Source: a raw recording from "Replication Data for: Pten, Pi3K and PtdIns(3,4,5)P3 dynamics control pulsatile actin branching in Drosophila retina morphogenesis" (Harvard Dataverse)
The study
The authors film living Drosophila retinas by confocal microscopy, mostly one projected stack a minute for about an hour. They compare wild-type eyes with eyes in which Pten, Pi3K or Rac is altered, using reporters of junctions, F-actin, myosin II, Abi, PIP3 and other proteins. Pi3K makes the membrane lipid PIP3 and Pten removes it.

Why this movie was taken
It is one of two listed Abi movies of eyes mutant for the Pi3K regulatory subunit Pi3K21B (deletion, EGUF method), alongside wild-type and pten3 mutant movies with the same reporter. The retina is seen face-on (pupal stage inferred, exact age not recorded). Grey is ubi-GFP::Abi, a subunit of the WAVE regulatory complex, which promotes branched actin assembly. In general, each ommatidium has four cone cells inside two primary pigment cells, surrounded by lattice cells and bristles. There are 60 frames about 60 s apart, 0 to 59.0 min; no stimulus is recorded. Scale is given as 0.106 µm per pixel; whether this holds after downscaling is unsure. Frames are z-aligned, Gaussian-smoothed z projections, so depth is lost. The eye is curved and the slab thin: changes in visible area, dark edges, fading or sudden whole-field jumps may be focus drift, bleaching or movement. Brightness is not comparable between movies.

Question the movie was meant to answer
Where is Abi found in the cells of a Pi3K21B mutant retina, and does its level or distribution change over about an hour?

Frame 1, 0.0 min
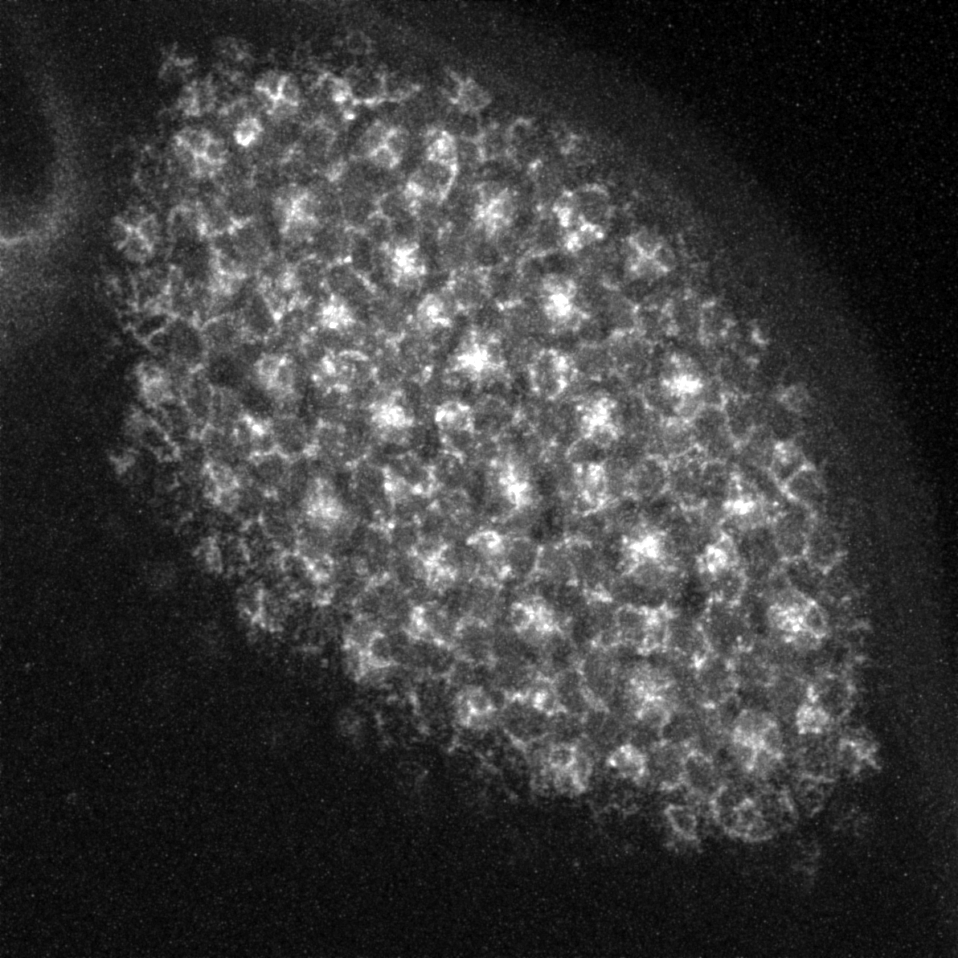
This is a Drosophila retinal epithelium, seen face-on while its cells are probably still settling into the eye lattice. Each ommatidium centres on four cone cells enclosed by two primary pigment cells, with lattice cells and bristle groups packed between units. Cells in such an epithelium adjust their contacts by balancing myosin-driven contraction against branched actin, which pushes the membranes on either side of a junction together. Rac activates the WAVE complex, and Abi is one of its subunits, so GFP::Abi shows where this machinery sits, though not whether it is active. PIP3 made by Pi3K can help recruit or activate WAVE in other cells. Losing the regulatory subunit Pi3K21B should lower PIP3, and the movie asks where Abi goes then.

Abi is still membrane-associated in this mutant: it lines many cell outlines as a thin, patchy network above a diffuse cytoplasmic pool. It is strongest in repeated clusters, probably the cone-cell groups at ommatidial centres; one near the eye margin shows an X of contacts, as expected where four cells meet. Smaller bright rings between clusters may be bristle groups. Because the ubi promoter is broadly active, this unevenness probably reflects local recruitment or stacked membrane more than expression. One frame cannot show whether the pools are stable.

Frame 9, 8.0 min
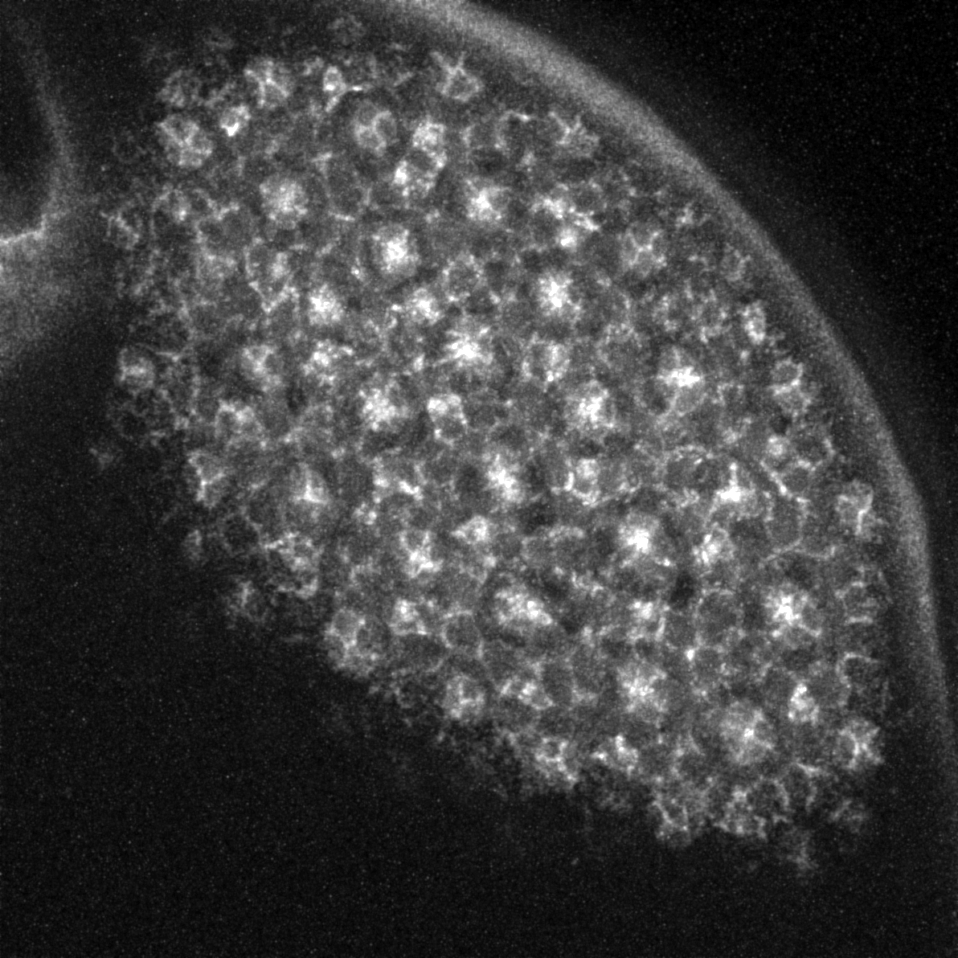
The ommatidia keep their Abi-rich centres: the same star-shaped clusters can be followed from minute to minute, with neighbours in the same arrangement and no cell clearly swapping places. That persistence supports a stable regional enrichment of the WAVE subunit, probably in the cone cells, despite the loss of Pi3K21B. PIP3 may be lowered rather than absent, or Rac and junctional proteins may hold the complex there.

Within this framework, Abi is less settled. Patches in clusters and along the thinner outlines between them change shape and brightness within a minute; one group briefly shows a bar-like streak from 1 to 3 min, then broken spots again. This could be WAVE complexes binding and leaving membranes as junctions adjust, but noise and small depth changes would also produce such flicker. No sustained gain or loss is evident. Along the side where a smooth rim appears outside the retina, a further cone-cell group emerges from about 2 min and shows branched internal contacts by 8 min. It comes into view with its whole neighbourhood while the retina slides slightly, so the curved eye is probably rising into the slab there rather than these cells recruiting Abi.

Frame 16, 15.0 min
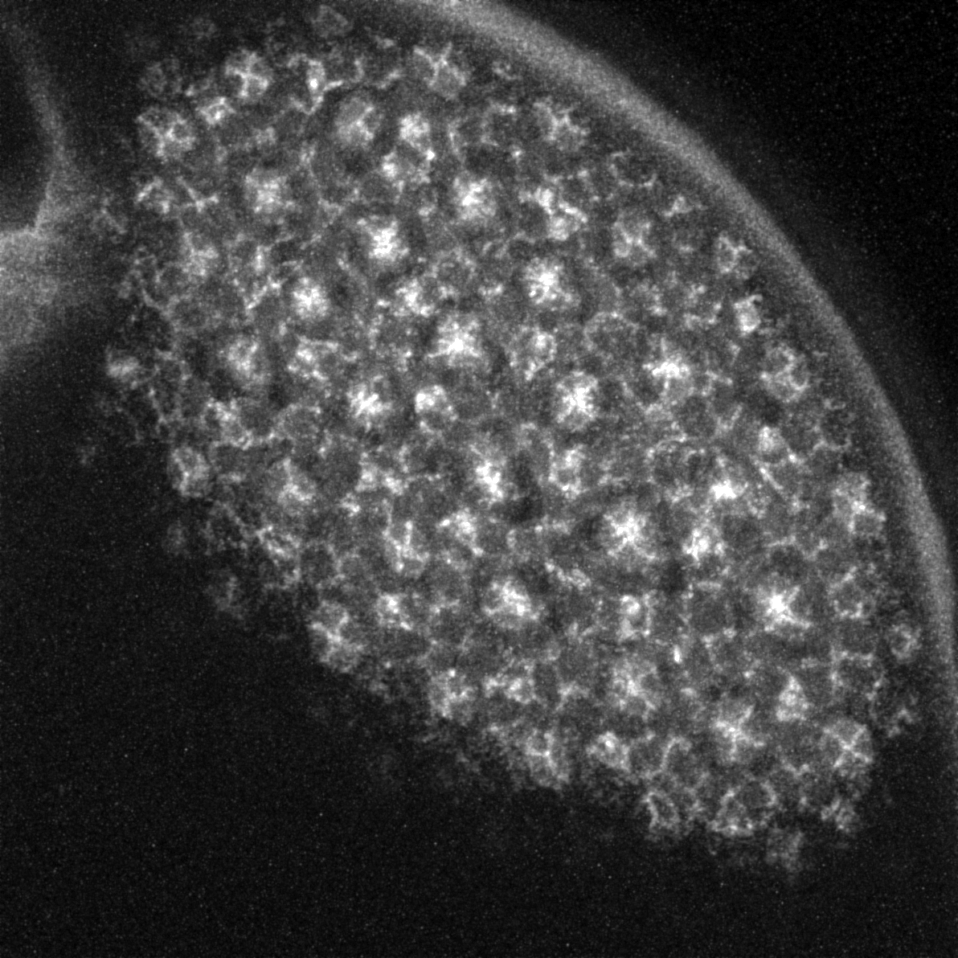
The retina keeps its arrangement: the same ommatidial centres stay Abi-rich, and no cell clearly changes neighbours. Several centres now resolve into star- or X-shaped contacts, among them the group that recently emerged beside the rim, whose crossed contacts are clear by 12 min. This strengthens the reading that these are cone-cell groups. Abi probably concentrates where cone-cell membranes meet, though a slightly different depth could also sharpen these figures.

Between the centres, Abi on many thinner outlines of surrounding cells, probably pigment cells, breaks into spots and re-forms short lines from minute to minute. This is not universal: one straight contact beside a small bright group, toward the rim, has carried a line of Abi since the first frame. No outline clearly lengthens or shortens steadily, so this looks like local turnover around a steady distribution, perhaps Rac-driven WAVE binding and release, although noise remains possible.

The retina shifts slightly as a sheet, and additional cell groups come into view along the rim. The curved eye moving through the slab explains this better than growth or new Abi recruitment. So far, lacking Pi3K21B has not produced progressive Abi loss from the contacts.

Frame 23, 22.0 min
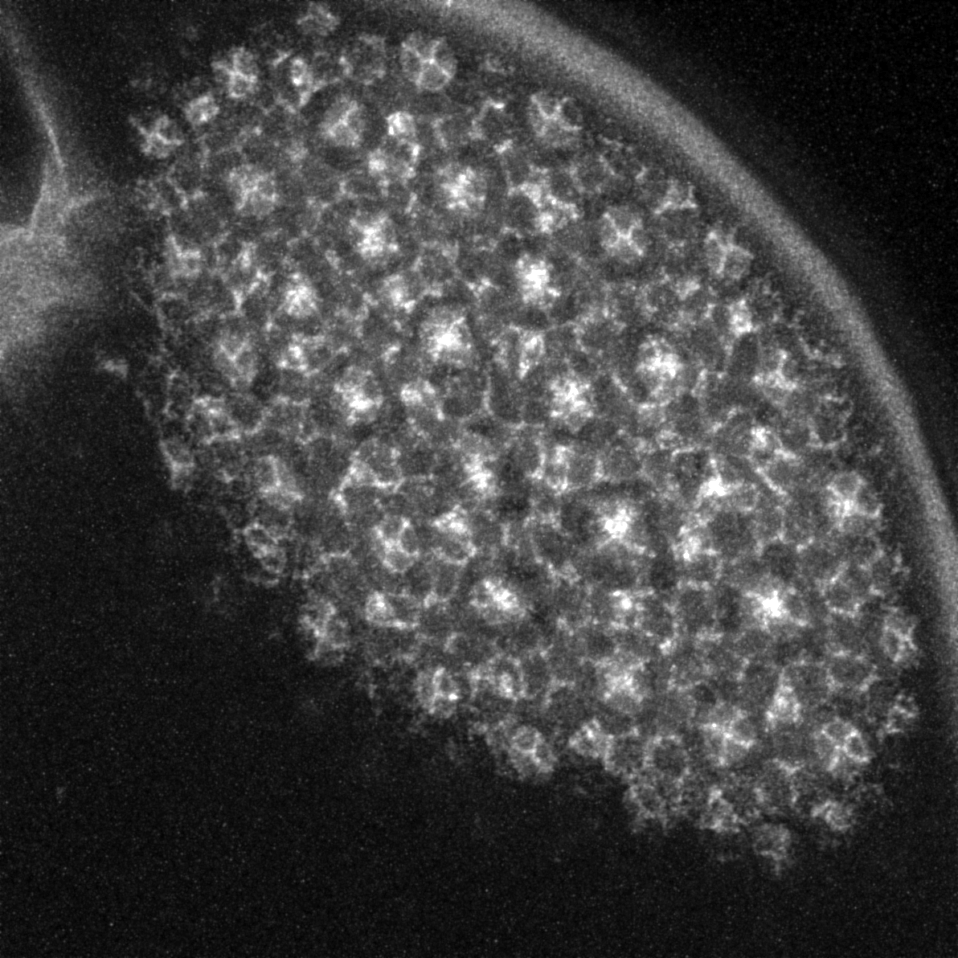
The cone-cell groups keep their Abi and their arrangement, but several now show their internal contacts more clearly. In one quartet a row in from the rim, an X sharpens inside a rounded outline over these minutes. On the side away from the rim, two compact clusters show dimmer, branched figures. Cells there also leave view along the adjoining edge while clusters elsewhere stay bright, so the curved retina is probably being sampled at a slightly different depth. True dispersal of Abi from those cone cells is less likely, though a projection cannot exclude it.

Among the surrounding, probably pigment, cells, many Abi spots still come and go, but the straight contact beside a small bright group toward the rim stays marked throughout the interval, as it has since the movie began. Abi can therefore persist at a junction for more than 20 minutes, even if individual WAVE complexes exchange there. The mutant still shows no redistribution of Abi and no clear neighbour exchange; the slow dimming of the whole tissue so far is under a tenth in the centre of the field and affects contacts no more than cytoplasm.

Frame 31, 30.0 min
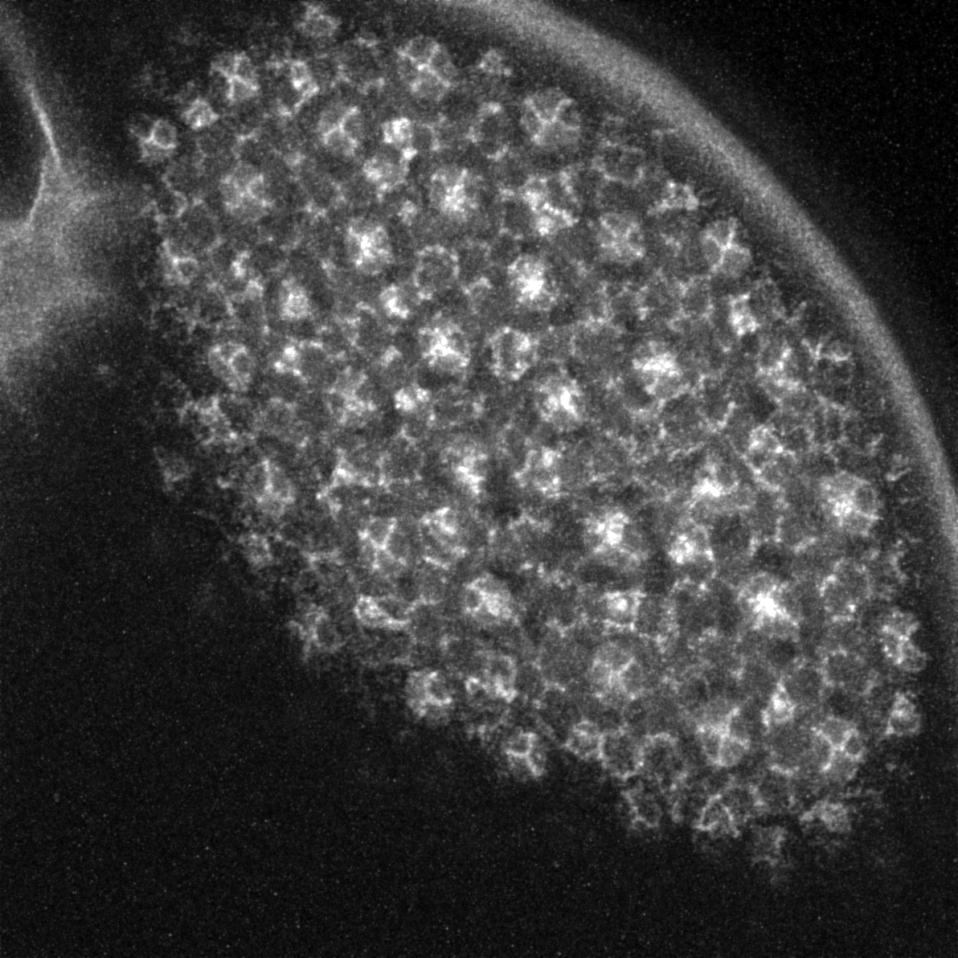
The mutant retina still holds Abi at its ommatidial centres, while Abi around them rearranges locally. Two small groups between bright centres near the middle of the eye show Abi as spotted rings with a brighter patch inside. Their outlines are not new: both could already be traced in earlier frames, and what changes now is where the bright patch lies and how complete the ring looks. These are probably bristle groups, whose several cells each carry WAVE complexes on their perimeters.

The straight contact toward the rim becomes fainter and more beaded between about 24 and 29 min, its excess over the adjoining cytoplasm falling by roughly a fifth, but Abi never leaves it and the line is recovering at 30 min. Junctional Abi therefore fluctuates around a retained level here, or the contact dips slightly out of the slab.

Cone-cell contacts sharpen and blur reversibly: one X is crisp at 23 and 26 min and softer by 30 min. Away from the rim, one group has shown three arms rather than four since about 8 min, so it may contain only three cone cells. Clusters on that side dim as edge cells leave view, again favouring shifting depth over Abi loss.

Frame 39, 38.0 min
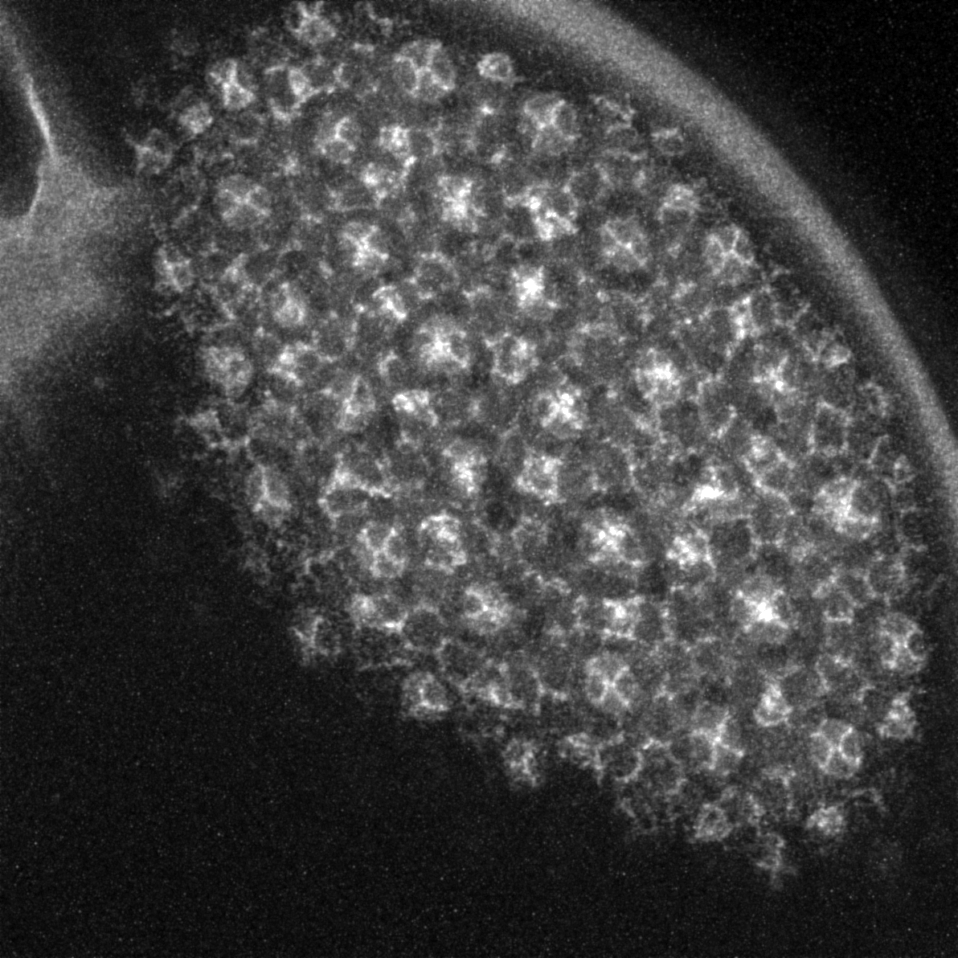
The cone-cell groups still hold Abi at their shared contacts, and no cell clearly changes neighbours, so the mutant is maintaining its WAVE pattern rather than losing or relocating it. The quartet beside the rim shows this best: its crossed contacts are readable throughout, from 31 to 38 min, while its rounded outer outline fills in until about 34 min. That order fits a quartet rising fully into the slab, with Abi already on its inner contacts, rather than new recruitment. Another quartet farther from the rim also shows an X within a rounded outline.

Abi around the smaller cells is more changeable. One polygonal outline near the rim is clear at 31 to 32 min, patchier from about 33 to 36 min, and legible again by 38 min. Because the same outline returns, the cell border probably persists while Abi coverage, or its depth in the slab, varies. The two central rings keep their outlines through these minutes, with spots along them brightening and fading, and the straight contact toward the rim is again a strong line at 36 to 37 min.

More cells appear along the rim while some opposite fade, again fitting a tilting or shifting eye.

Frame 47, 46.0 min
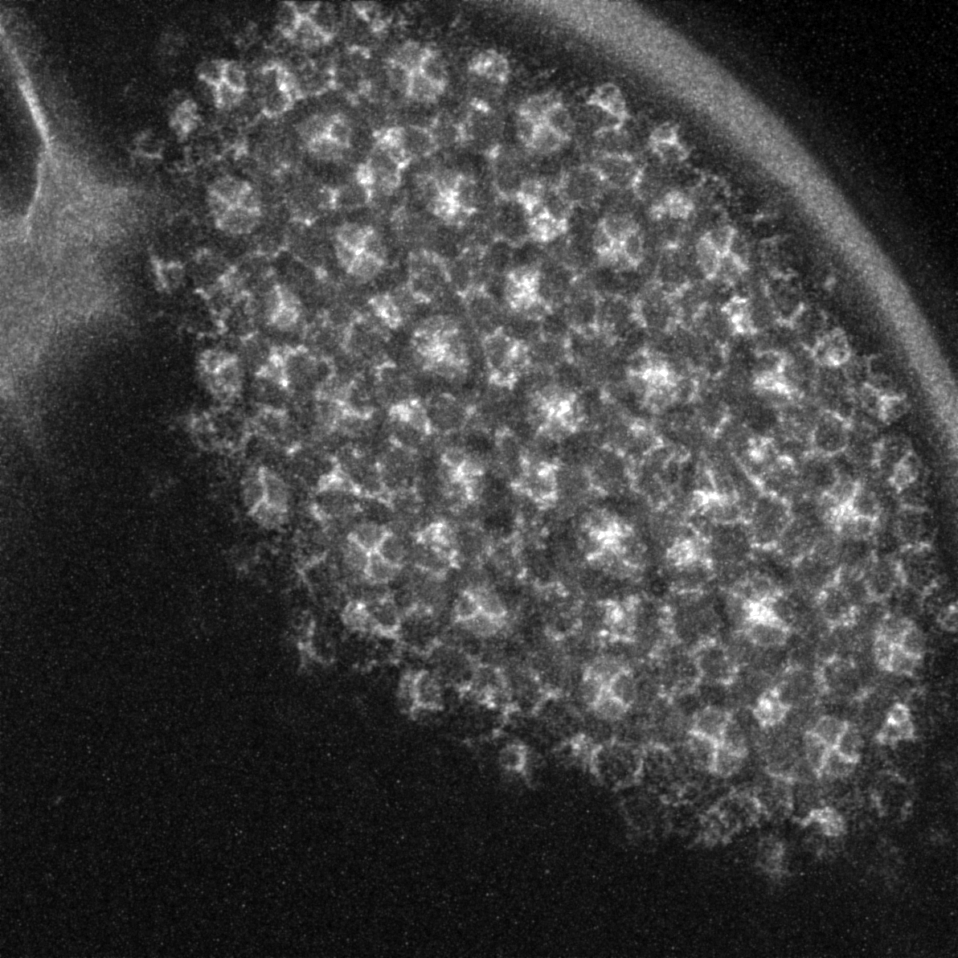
The mutant cone cells keep Abi at their shared contacts, and the ommatidia hold their arrangement. The quartet beside the rim keeps crisp crossed contacts up to about 45 min and is slightly softer at 46 min. Farther from the rim, several quartets that already showed an X at 38 min still show it, so this is a retained pattern rather than a fresh one. One group away from the rim still has only three arms, as it has for over half an hour, which makes an ommatidium with three cone cells more likely than a passing focus effect.

The smaller cell groups change more. One near the rim, probably a bristle group, shows a small square outline at 42 to 44 min and looks more compact by 46 min. A similar box was visible around 10 to 15 min, so Abi on its perimeter appears to come and go in emphasis while the group itself stays. Without a separate junction marker, changes in apex size, Abi distribution and depth cannot be told apart.

The straight contact between surrounding cells stays marked throughout, again without clear neighbour exchange. Abi still shows local fluctuation around a stable pattern, while the tissue as a whole has dimmed slowly.

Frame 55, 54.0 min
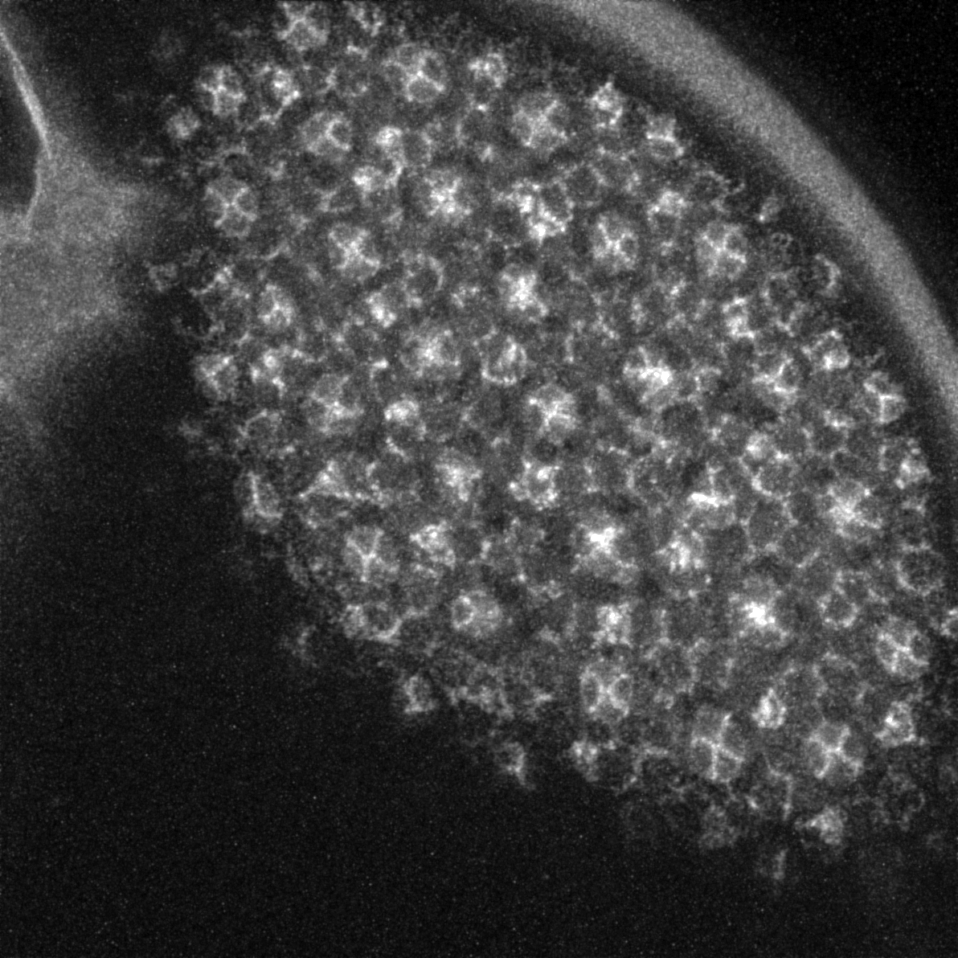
The mutant retina still keeps Abi concentrated at cone-cell contacts as the hour nears its end, and its cells show no clear neighbour exchange. Several quartets, near the rim and on the opposite side of the eye, show crossed contacts inside rounded outlines, but they are not becoming sharper overall: the quartet beside the rim is softer than at 45 min while others stay crisp. New small outlines emerge beside the rim while some opposite edge cells fade, so slight tilt probably explains much of this difference between neighbours, rather than Abi recruitment or loss.

Abi on the straight contact between surrounding cells forms a continuous line through 49 min, then becomes weaker and more beaded from 50 min. It does not disappear: the same contact is still traceable at 54 min, between the same cells. It dimmed and recovered once before, at about 24 to 30 min, so WAVE occupancy there seems to rise and fall over minutes on a junction that persists, though slow dimming of the tissue and small depth changes contribute. The movie therefore gives no sign that Abi's residence at this contact is limited to minutes, and individual complexes cannot be followed here.

